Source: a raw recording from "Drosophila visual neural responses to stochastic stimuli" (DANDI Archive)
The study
The authors image neurons of the motion-detection circuit in the optic lobe of living fruit flies by two-photon microscopy during visual stimulation. They manipulate single cell types to ask how the timing of excitatory and inhibitory inputs relates to speed tuning. T4 (light edges) and T5 (dark edges) are direction-selective; T4 receives excitation from Mi1 and Tm3 and inhibition from Mi4 and the amacrine cell CT1.

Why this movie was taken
It is one of many recordings comparing manipulated flies with genetic controls, and was not chosen for what it shows. In this female, tetanus toxin blocks synaptic output of CT1; T4 and T5 express GCaMP6f (brighter when calcium rises). Left: fluorescence, fixed contrast. Right: dF/F against each pixel's 25th percentile in this clip, from -34.0% (black) to +238.6% (white), dim pixels damped. The clip covers 0 to 59.69 s, the first 780 of 12762 raw frames, 4 averaged per frame (about 0.31 s), assuming the stated 13 Hz. Smoothing is 1 px. Stored frames appear already motion-corrected, so black margins and jumps may occur; bleaching is uncorrected. Stripes or uniform flicker are probably stray stimulus light. Stimulus content and timing, scale and orientation are not known.

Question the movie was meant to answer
How, if at all, does calcium in T4 and T5 change over time and across the field during a visual-stimulus session when CT1 output is blocked?

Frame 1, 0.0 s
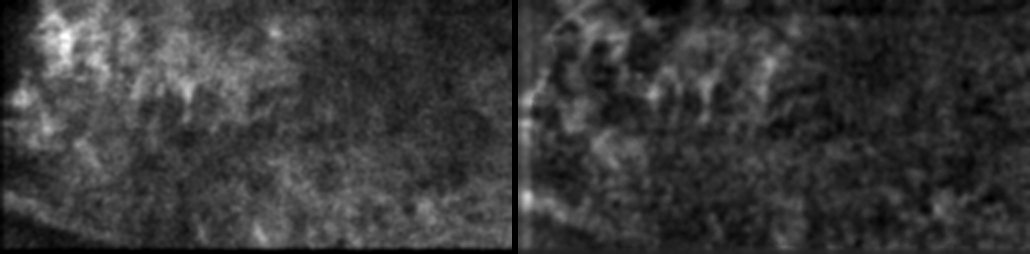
T4 and T5 cells report local motion to the fly's brain: T4 dendrites in the medulla read moving light edges, T5 dendrites in the lobula read dark ones, and both send axons to the lobula plate, where four layers each represent one direction. In T4, excitation from Mi1 and Tm3 meets inhibition from Mi4 and CT1, and the relative timing of these inputs helps decide which direction and speed drives the cell. CT1 is a single wide-field cell whose terminals in each column are thought to work almost independently; it contacts T5 even more heavily than T4 and is the only inhibitory columnar input to T5 dendrites (PMC6338461). Here tetanus toxin cleaves synaptobrevin in CT1, so its vesicle release should be blocked while the other inputs remain. If that inhibition normally restrains T4 and T5, their calcium responses could become larger, longer or less selective.

At the start the neurons are slightly above their low-calcium baseline: dF/F averages about 16% over the field, and about 40% in the patch of neuropil where GCaMP6f fluorescence is strongest, probably densely packed axon terminals or other neurites. Some finger-like processes next to it also sit above baseline. That could be weak activity, but the outlined edges also fit a slight tissue shift. The close-up region shows only faint mottling, with no organised response.

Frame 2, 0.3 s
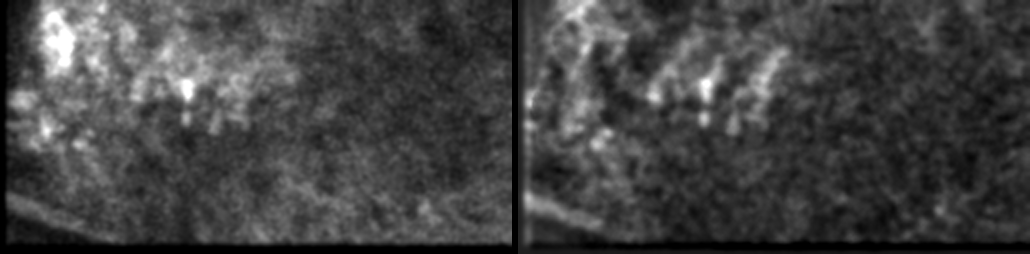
Calcium appears to rise across much of the labelled tissue at once, most strongly in a few T4/T5 neurites. Within one 0.3 s step the field's average dF/F doubles from about 16% to 31%, the terminal-rich patch goes from about 40% to 90%, and the tips of several finger-like processes brighten in both raw GCaMP6f fluorescence and dF/F, most clearly one compact spot with a smaller one just beyond it. GCaMP6f can rise this fast when voltage-gated calcium channels open during depolarisation, and compact spots would fit axonal swellings or dendritic branches of a few cells, each sampling a small part of the visual field.

The black margins show that the tissue moved in this step and the thin strip along the tissue edge brightens, so a focus change may contribute. The frames are already realigned, however, to within about a pixel, so sideways displacement alone is a weak explanation. Three of four other flies of this dataset, one of them a control without toxin, also show a field-wide rise in the first second. A shared trigger is therefore likely, perhaps the start of scanning or of display light, and nothing here points to loss of CT1 output.

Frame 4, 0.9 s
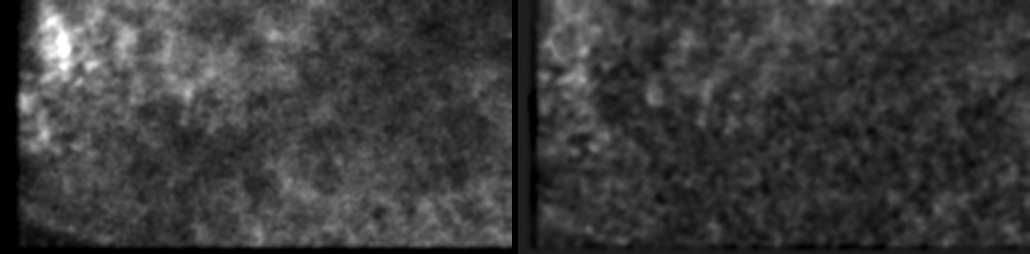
The T4/T5 neurites that brightened are returning toward baseline, as expected if calcium is cleared after a brief input by pumps and buffers, with GCaMP6f then releasing its calcium. The compact spot and neighbouring finger-like processes are dimmer but still distinct at 0.6 s, and by 0.9 s they are barely above the surrounding neuropil. The terminal-rich patch falls more slowly: its dF/F holds near 90% at 0.6 s and is still about 60% at 0.9 s, when the field average has come down to about 20%. No new group of neurites takes over.

Thin processes losing their signal before the dense patch would fit faster calcium clearance where surface is large relative to volume. It would also fit thin processes leaving focus, because the tissue-edge strip fades too and the black margin widens, so part of the change is still movement. But the whole labelled tissue falls together while the background outside it does not, and that favours a real, shared calcium decay. One short event says nothing yet about prolonged responses without CT1 output.

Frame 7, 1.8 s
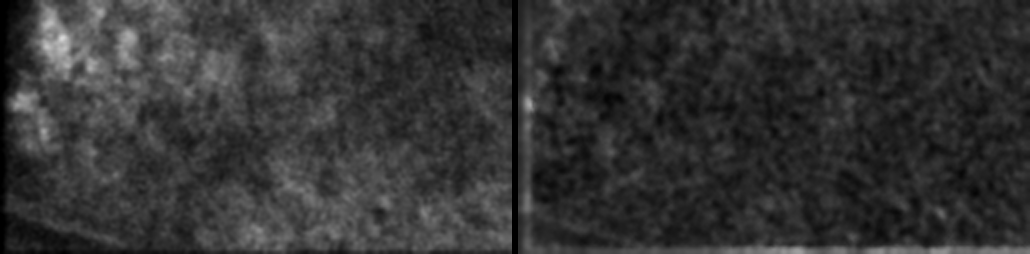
The T4/T5 neurites are settling to rest, with no sustained or spreading calcium response. The compact process that brightened first is barely separable from the neuropil, the terminal-rich patch falls from about 60% dF/F at 0.9 s to under 20% by 1.5 s, and the field average reaches about 7% by 1.8 s. This smooth fall over 1 to 2 s, in raw GCaMP6f fluorescence as well as dF/F, fits calcium clearance and indicator unbinding after one shared input. Rims and streaks within the patch at 1.2 s show that the tissue is also shifting slightly, which distorts fine outlines but would not lower the whole field.

One small cluster of neurites far from the patch brightens at 1.5 s and is nearly back by 1.8 s. It could be a brief local input, but it lies beside a shifting margin, so I would not count it as a response. The bright borders at 1.8 s are tissue re-entering usually empty pixels. Removing CT1 release evidently does not keep these cells continuously at high calcium here, though the stimulus state is unknown.

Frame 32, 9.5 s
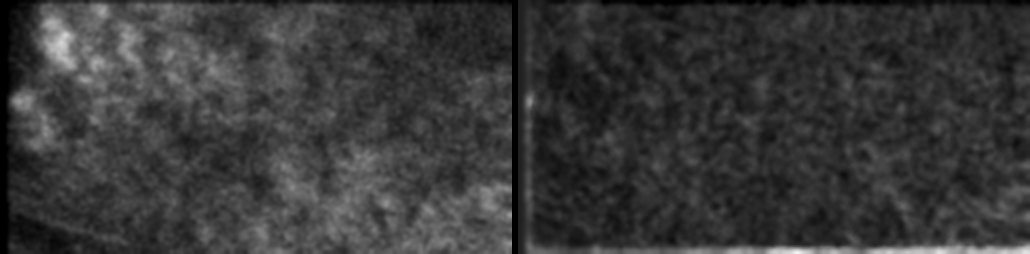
T4/T5 cells sit near their lowest calcium from about 2 to 8 s, broken by short local transients. The terminal-rich patch and the compact cluster beside it brighten together twice, in raw GCaMP6f fluorescence and dF/F. At 5.8 s they do so for a single 0.3 s sample, the patch jumping from near zero to about 30%. A larger response builds from 8.0 s, peaks at 8.6 s at about 50%, and has halved by 8.9 s. The signal fills the interior of the processes, whereas at 3.1 and 5.5 s the same tissue gave only rims and a darker patch, so this looks like activity, though a focus change is not fully excluded.

A small, diffuse group of neurites well away from the patch also rises at 4.0 to 4.3 s and is gone by 4.6 s, possibly a separate local input. Probably brief, restricted excitation opens calcium channels in a few cells, then calcium is cleared. So even without CT1 release these signals end within about a second, perhaps through remaining inhibition such as Mi4 and C3 for T4, or simply because excitation stops.

From about 8.5 s the whole field also drifts up, from about 4% to above 10% dF/F. Four other flies, two of them controls, begin a similar rise at 7.5 to 10 s, so a shared stimulus has probably started.

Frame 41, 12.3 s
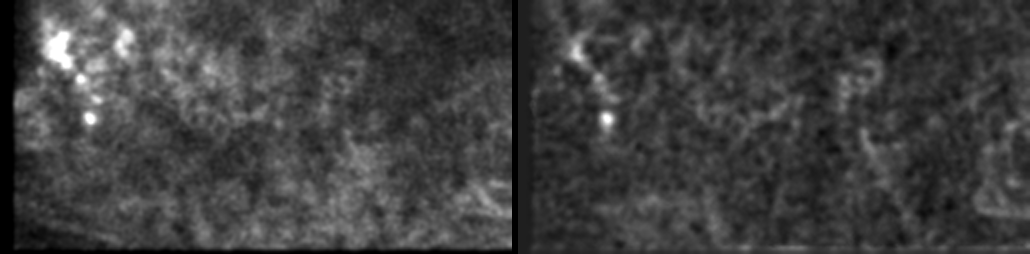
T4/T5 neurites respond at two places in turn while calcium across the field is gently rising. At 10.8 s finger-like processes midway across the tissue brighten for one 0.3 s sample, with a weak remnant at 11.1 s; they lie in the same finger-bearing region that was active at the start. Then at 11.7 s a chain of swellings running from the terminal-rich patch to one intense, compact spot rises in both raw GCaMP6f fluorescence and dF/F. It is still bright, and the end spot slightly brighter, at 12.3 s. Swellings strung along a thin process fit presynaptic boutons, where depolarisation opens calcium channels; one or a few cells would be enough. Meanwhile average dF/F climbs from about 13% to above 20%, so the surrounding neuropil is no longer quite at rest.

Focus remains a rival. The tissue shifts at 11.7 s, just as the chain appears, and by 12.3 s a looped process and thin outlines elsewhere have also sharpened. The end spot was already faintly visible at 9.8 and 10.2 s, so the neurite was there all along. A decay without movement would favour calcium. Three other flies, two of them controls, start strong local responses at 11.1 to 11.7 s, which makes a shared stimulus the likely driver.

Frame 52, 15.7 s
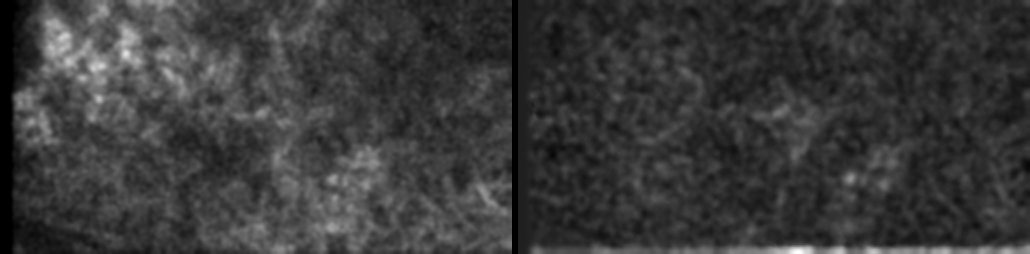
Calcium now rises in T4/T5 groups progressively farther from the terminal-rich patch, as expected if an edge crosses the retinotopic map. The beaded neurite beside the patch peaks at about 12.6 s. A branched process midway across the tissue follows, growing from 12.6 s, peaking at 13.2 s near 75% dF/F and fading from 13.8 s. A diffuse group beyond it appears at 13.5 s, resolves into puncta by 14.2 s and still stands out at 15.1 s when most of the field is flat, then fades by 15.7 s. Probably neighbouring columns receive excitation one after another, each opening calcium channels for a second or two.

The beaded neurite's decline is uneven: it weakens by 13.5 s and partly recovers at 14.5 s, when its end spot looks doubled, so movement still contributes. But an ordered march across the tissue is hard to get from focus alone. Four other flies have strong responses in this period; in three, two of them controls, a narrow band of activity crosses the field between about 11 and 15 s. The order is therefore probably stimulus-driven, and such a sweep does not depend on losing CT1 release. The background also ebbs, from about 29% average dF/F at 13.2 s to 14% at 15.7 s.

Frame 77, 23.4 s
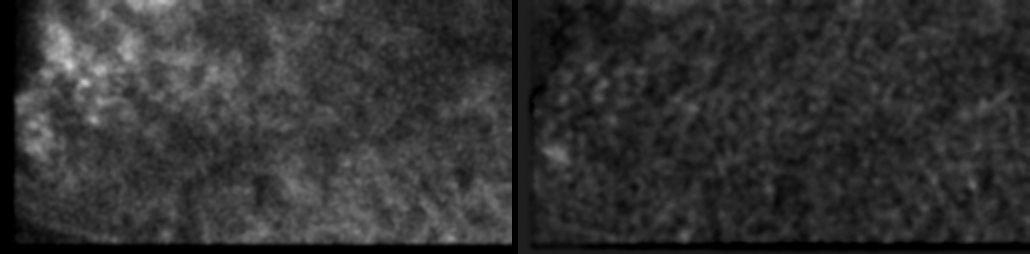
T4/T5 cells give their broadest response since the start of the clip, as two successive groups of neurites. At 19.7 s a chain of puncta leads into a diffuse band across previously quiet neuropil, with a separate spot in the distant neuropil; the band is dimmer at 20.0 s and gone at 20.3 s. After two quiet samples, at 20.9 s a hooked process, compact clusters and diffuse signal stand out nearer the terminal-rich patch, weaken at 21.2 s and are largely gone by 21.5 s. Each group is therefore high for only about 0.6 s, and all are near rest by 22.2 s.

Two groups lighting up in turn, the second closer to the patch, could mean something crossing neighbouring retinotopic positions, but the gap between them fits two separate inputs equally well. Movement alone explains this poorly, because whole regions rise in raw GCaMP6f fluorescence and dF/F, although the tissue edge also brightens at 20.9 s. Four other flies are almost silent at these times, so this pair may be specific to this fly, its viewing position or its own movement.

The distant group had not finished at 15.7 s: it remains faintly visible through 18.2 s, favouring prolonged or repeated input. Whether CT1 silencing contributes is unknown.

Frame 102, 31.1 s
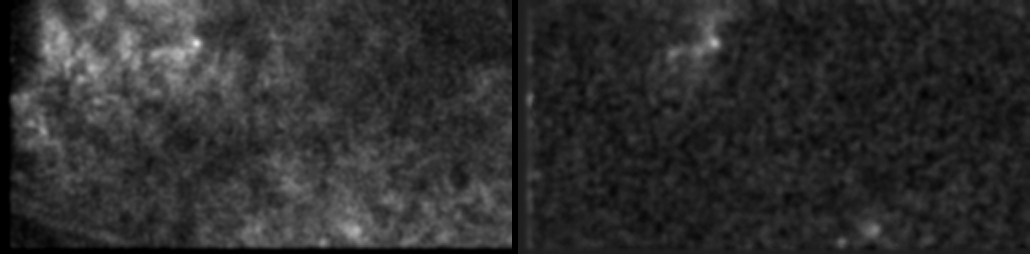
T4/T5 neurites in the distant neuropil now give the strongest sustained response so far, and it follows one nearer the patch. From rest at 24.6 s, a diffuse patch midway across the tissue rises first, at 25.2 s. The distant cluster is only just visible at 25.5 s and clear at 25.8 s, as the mid-tissue patch starts to fade. The cluster grows, adding a looped process and a thin arching one, and peaks at about 27.4 s. The thin processes fade by 28.6 s, but the compact core stays above half its peak for about 3.5 s, drops by 29.5 s and leaves a residue at 31.1 s.

The order, outward from the patch by about half a second, fits an edge crossing neighbouring columns. Three other flies, including both controls, show a band of activity crossing the field between about 24 and 27 s, so a shared stimulus is likely. The core's long response suggests prolonged or repeated input there, or slower clearance in larger swellings; it outlasts several margin shifts. One control also has a spot that stays active for about 3 s after its sweep passes, so such persistence does not require loss of CT1 inhibition.

At 30.8 to 31.1 s a branched process ending in a sharp spot brightens beside the terminal-rich patch, a separate local event.

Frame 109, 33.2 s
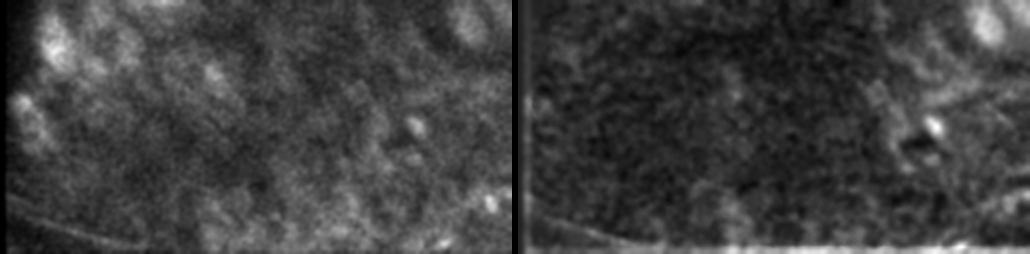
T4/T5 calcium first falls back to rest, then a strong change begins at the end of the tissue farthest from the terminal-rich patch. The branched process beside the patch is almost gone by 31.4 s, and the distant cluster's residue fades over about 1 s. A small V-shaped neurite in quiet neuropil brightens at 31.4 s, holds through 32.0 s and is gone by 32.6 s, fitting a brief local excitation followed by calcium clearance. The nearly flat field at 32.6 s again shows no persistent activation without CT1 release.

From 32.9 s rounded profiles, thick strands and an intense spot beside a dark hollow appear in the far neuropil, and average dF/F jumps from near zero to above 20% by 33.2 s. Movement is part of it: the tissue edge sharpens and shifts. But the terminal-rich side keeps almost the same appearance while the far side is transformed, so a uniform change of depth does not explain the step. The four other flies of the dataset, two of them controls, also become active between 32.6 and 33.8 s. Probably a shared stimulus has started to excite cells at this end of the map, with local movement adding to the picture. The rounded profiles could be cell bodies or large neurites.

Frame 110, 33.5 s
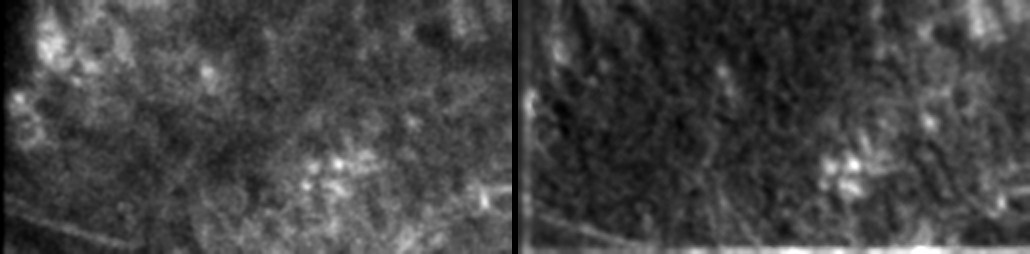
Activity has moved inward: a compact group of T4/T5 neurites has probably just risen in calcium, closer to the terminal-rich patch than the change at 33.2 s. Within one 0.3 s step, four or five puncta with faint processes beside them appear in neuropil that was nearly flat, in both raw GCaMP6f fluorescence and dF/F. Closely packed swellings rising together fit boutons or dendritic branches of one or a few neighbouring cells sharing a local input, with depolarisation opening calcium channels. Since 32.9 s the centre of the active region has shifted steadily toward the patch, which would fit an edge moving across the retinotopic map.

Movement is still a rival. The dark hollow disappears, its neighbouring spot dims, and the rounded profile at the far edge breaks into streaks; calcium alone does not reshape structures like this, so the far tissue is also moving. The terminal-rich side, in contrast, looks much as it did at rest, which argues against the whole plane having changed depth. The puncta could be bright neurites newly brought into focus, and their fading while the surrounding anatomy stays put would favour activity. Nothing here yet bears on lost CT1 release.

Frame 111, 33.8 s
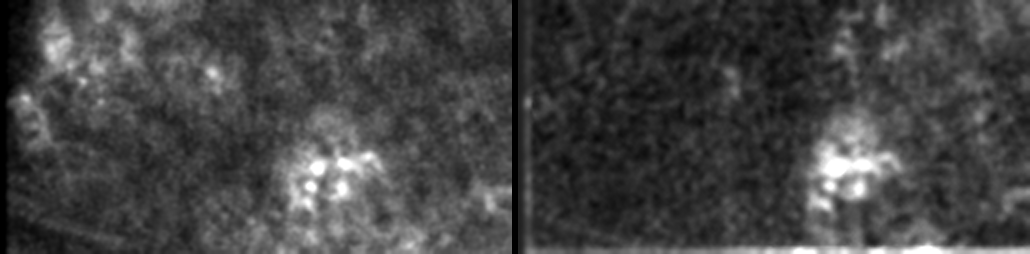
Calcium in the compact group of T4/T5 neurites is still climbing, and this now looks like real activity rather than neurites moving into focus. The puncta brighten strongly in both raw GCaMP6f fluorescence and dF/F, with several reaching the top of the dF/F scale, while a curved process beside them and a diffuse halo rise too; the group's average dF/F doubles from about 60% to 125%. Meanwhile the far neuropil falls back toward baseline. Excitation leaving one stretch of tissue as it arrives in the next, nearer the terminal-rich patch, is what an edge moving over the retinotopic map would produce. A returning plane would not easily raise one cluster so sharply while the far side settles, although the puncta have changed arrangement slightly, so some movement persists.

The rise spans at least two 0.3 s steps, as expected if depolarisation keeps calcium channels open and GCaMP6f accumulates bound calcium. The swellings are probably boutons or branch points of a few neighbouring cells sharing a local input, and the halo their finer or out-of-focus neurites. Its sharp spatial limit shows that excitation stays local without CT1 release. Controls in the same dataset show equally confined groups at this time, so this confinement looks normal.

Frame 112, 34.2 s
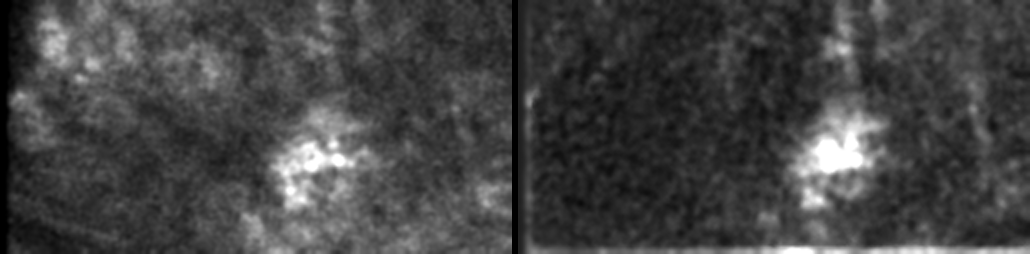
The compact group of T4/T5 neurites reaches its calcium peak, with activity now concentrated in the core. The two brightest swellings merge into one area at the top of the dF/F scale, a short branch above them brightens, and the group's average dF/F edges up from about 125% to 140%, the highest of the event. One swelling below the core stays bright, while the others beside it fade to a faint arc and the curved process at the side is mostly lost. Neighbouring swellings could differ because they belong to different cells with different input timing, or because small compartments clear calcium sooner.

The gain over the previous step is small, and the group has shifted slightly, so bright neurites sliding onto previously dim tissue could add to it. I would call this the top of the response rather than a steep further rise. A strand of weak spots extends beyond the cluster, possibly connected neurites or other cells at the same retinotopic position, and the first hint of signal appears on the side nearer the terminal-rich patch. The patch side itself stays near rest, so excitation remains local.

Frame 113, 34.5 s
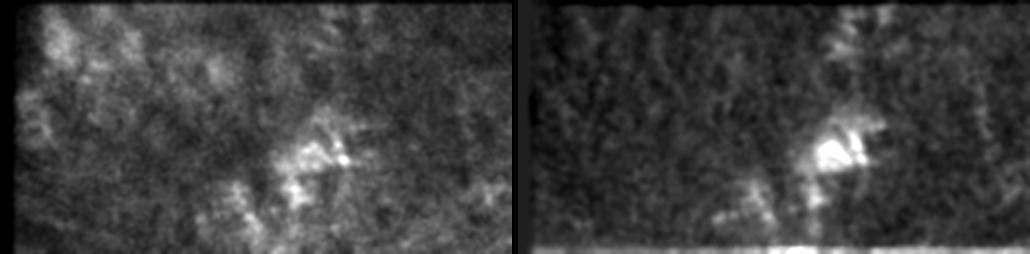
Calcium in the compact T4/T5 group is just past its peak, while a second group of neurites beside it, on the side nearer the terminal-rich patch, rises strongly. The core stays near the top of the dF/F scale but shrinks, its halo thins and a gap opens between it and the short side branch; the group's average dF/F falls from about 140% to just above 100%. Raw GCaMP6f fluorescence falls too, as expected if excitation has eased and calcium is cleared first from finer neurites. The swelling below the core persists as part of a stalk.

The new group is a forked process with several puncta, brighter in both raw fluorescence and dF/F and already near 70%. It lies next in line in the direction that activity has been travelling since it began at the far end of the tissue at 32.9 s, so neighbouring cells receiving the same moving stimulus slightly later is now the likeliest reading. The margins shift again, and a change of focus may have sharpened the fork, but a run of steps in one direction over 1.6 s is hard to explain by movement alone.

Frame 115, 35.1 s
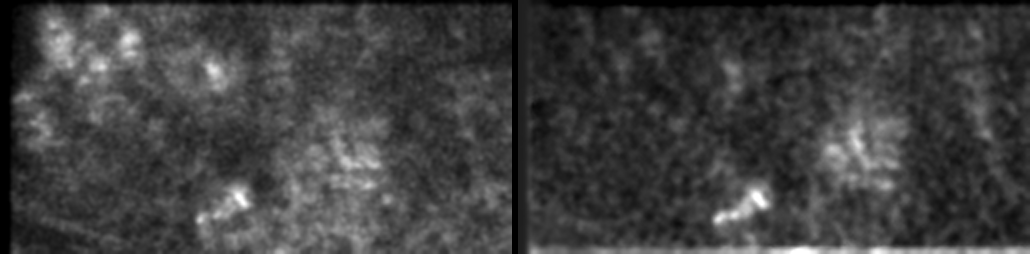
The compact T4/T5 group is now losing calcium while the neighbouring group, nearer the terminal-rich patch, reaches its own high point; their peaks are about 0.6 s apart. The first group falls from its 34.2 s maximum to about half that by 35.1 s, though its short side branch stays intense until 34.8 s and then drops. Neighbouring compartments therefore do not fall together, perhaps because they belong to different cells. The second group condenses from a fork into a beaded process with a bright end swelling, peaks at 34.8 s near 100% dF/F in its region, and holds at 35.1 s.

Successive excitation of adjacent retinotopic positions fits best, because this is the latest step of an advance that began at the far end of the tissue. In three other flies, one of them a control, a narrow band of activity also travels across the field between about 33 and 37 s, in the reverse of the direction it took in each fly at about 12 s, as a stimulus reversing direction would cause. Focus may still shape details: one arm of the fork disappears and fine branches emerge beside the fading core. Without CT1 release this strong response stays local, moves on and does not persist.

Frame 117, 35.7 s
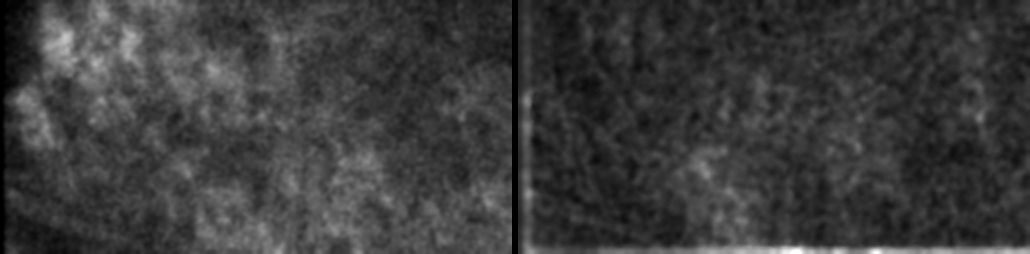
Both active groups of T4/T5 neurites fall toward resting calcium within about 0.6 s. The beaded process falls hardest: its end swelling goes from the top of the dF/F scale to a modest spot by 35.4 s and is gone at 35.7 s. The first group's fine branches blur into a weak diffuse patch, then vanish. If excitation has ended, pumps and buffers clearing calcium from thin neurites could produce a fall this quick, which is near the limit for GCaMP6f. The last weak signal lies still nearer the terminal-rich patch, where the advancing activity would be expected next.

The two groups rose at different times but end together, and raw GCaMP6f fluorescence loses some sharpness at 35.7 s, so a small change of focus may have shortened the decay. Even so, a typical spot in this sweep stayed above half its peak for about 0.9 s, against 0.6 to 0.9 s in two control flies at the same stage. That gives no clear sign of prolongation without CT1 release, but so few flies cannot settle it. The field as a whole has not fully recovered: average dF/F is still about 18%, against near zero just before the event.

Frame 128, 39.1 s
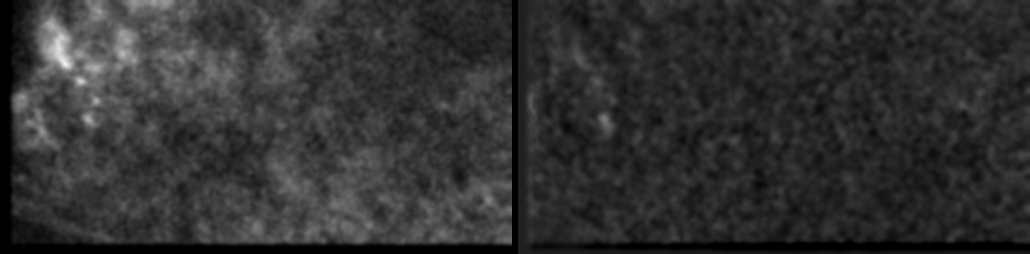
T4/T5 calcium has left its peak but not quite reached rest, and two weak, short local events break through. The residue near the beaded process is gone by 36.3 s and no group stands out through 36.9 s, yet average dF/F across the field stays near 10%, above the near-zero level before 33 s. The two control flies show a similar slow tail, so it probably reflects the shared stimulus or slow recovery rather than lost CT1 release.

At 37.5 s a hooked neurite and, apart from it, a diffuse branching patch rise together in dF/F, and the hook is clear in raw GCaMP6f fluorescence too. The hook is lost by 37.8 s, whereas the patch dims more slowly and is flat by 38.2 to 38.5 s. Brief excitation of a few cells would fit, with thin processes clearing calcium sooner, but the margin shifts during this step, so the hook may simply have passed through focus.

A short strand beside the terminal-rich patch then appears from 38.2 s, is clearest at 38.5 s and shrinks to one end spot by 39.1 s. It lies where the beaded neurite was active around 12 s, so it may be the same cell responding weakly. Response size clearly varies greatly from event to event.

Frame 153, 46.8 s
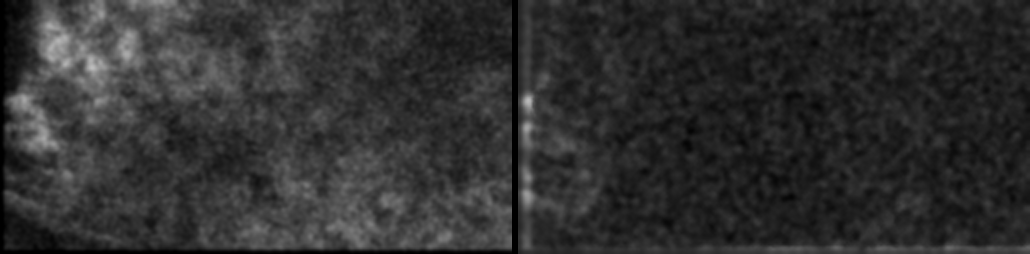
A short chain of T4/T5 swellings gives the strongest event of this interval, after several seconds with only weak signals. At 43.1 s the terminal-rich patch rises weakly and diffusely in raw GCaMP6f fluorescence and dF/F. By 43.7 s a hooked row of swellings at its border is bright; it is near the top of the dF/F scale at 44.0 and 44.3 s, weaker at 44.6 s and almost gone at 44.9 s, so it lasts about 1.2 s. At 44.0 s a separate column of puncta in the distant neuropil flashes too, fading at 44.3 s and gone at 44.6 s. Boutons of one or a few depolarised cells would fit each, and two distant groups overlapping in time suggest a common or widespread stimulus rather than one local spot.

The chain is already bright at 43.7 and 44.0 s, before the clear tissue movement at 44.3 s, so it is not simply a structure shifted into view. The oblique streaks at 41.5 s and edge signals at 46.8 s are mostly displacement. Average dF/F falls from about 10% to a few percent by 46.8 s. The quiet field again shows recovery without CT1 release, not whether its speed is normal.

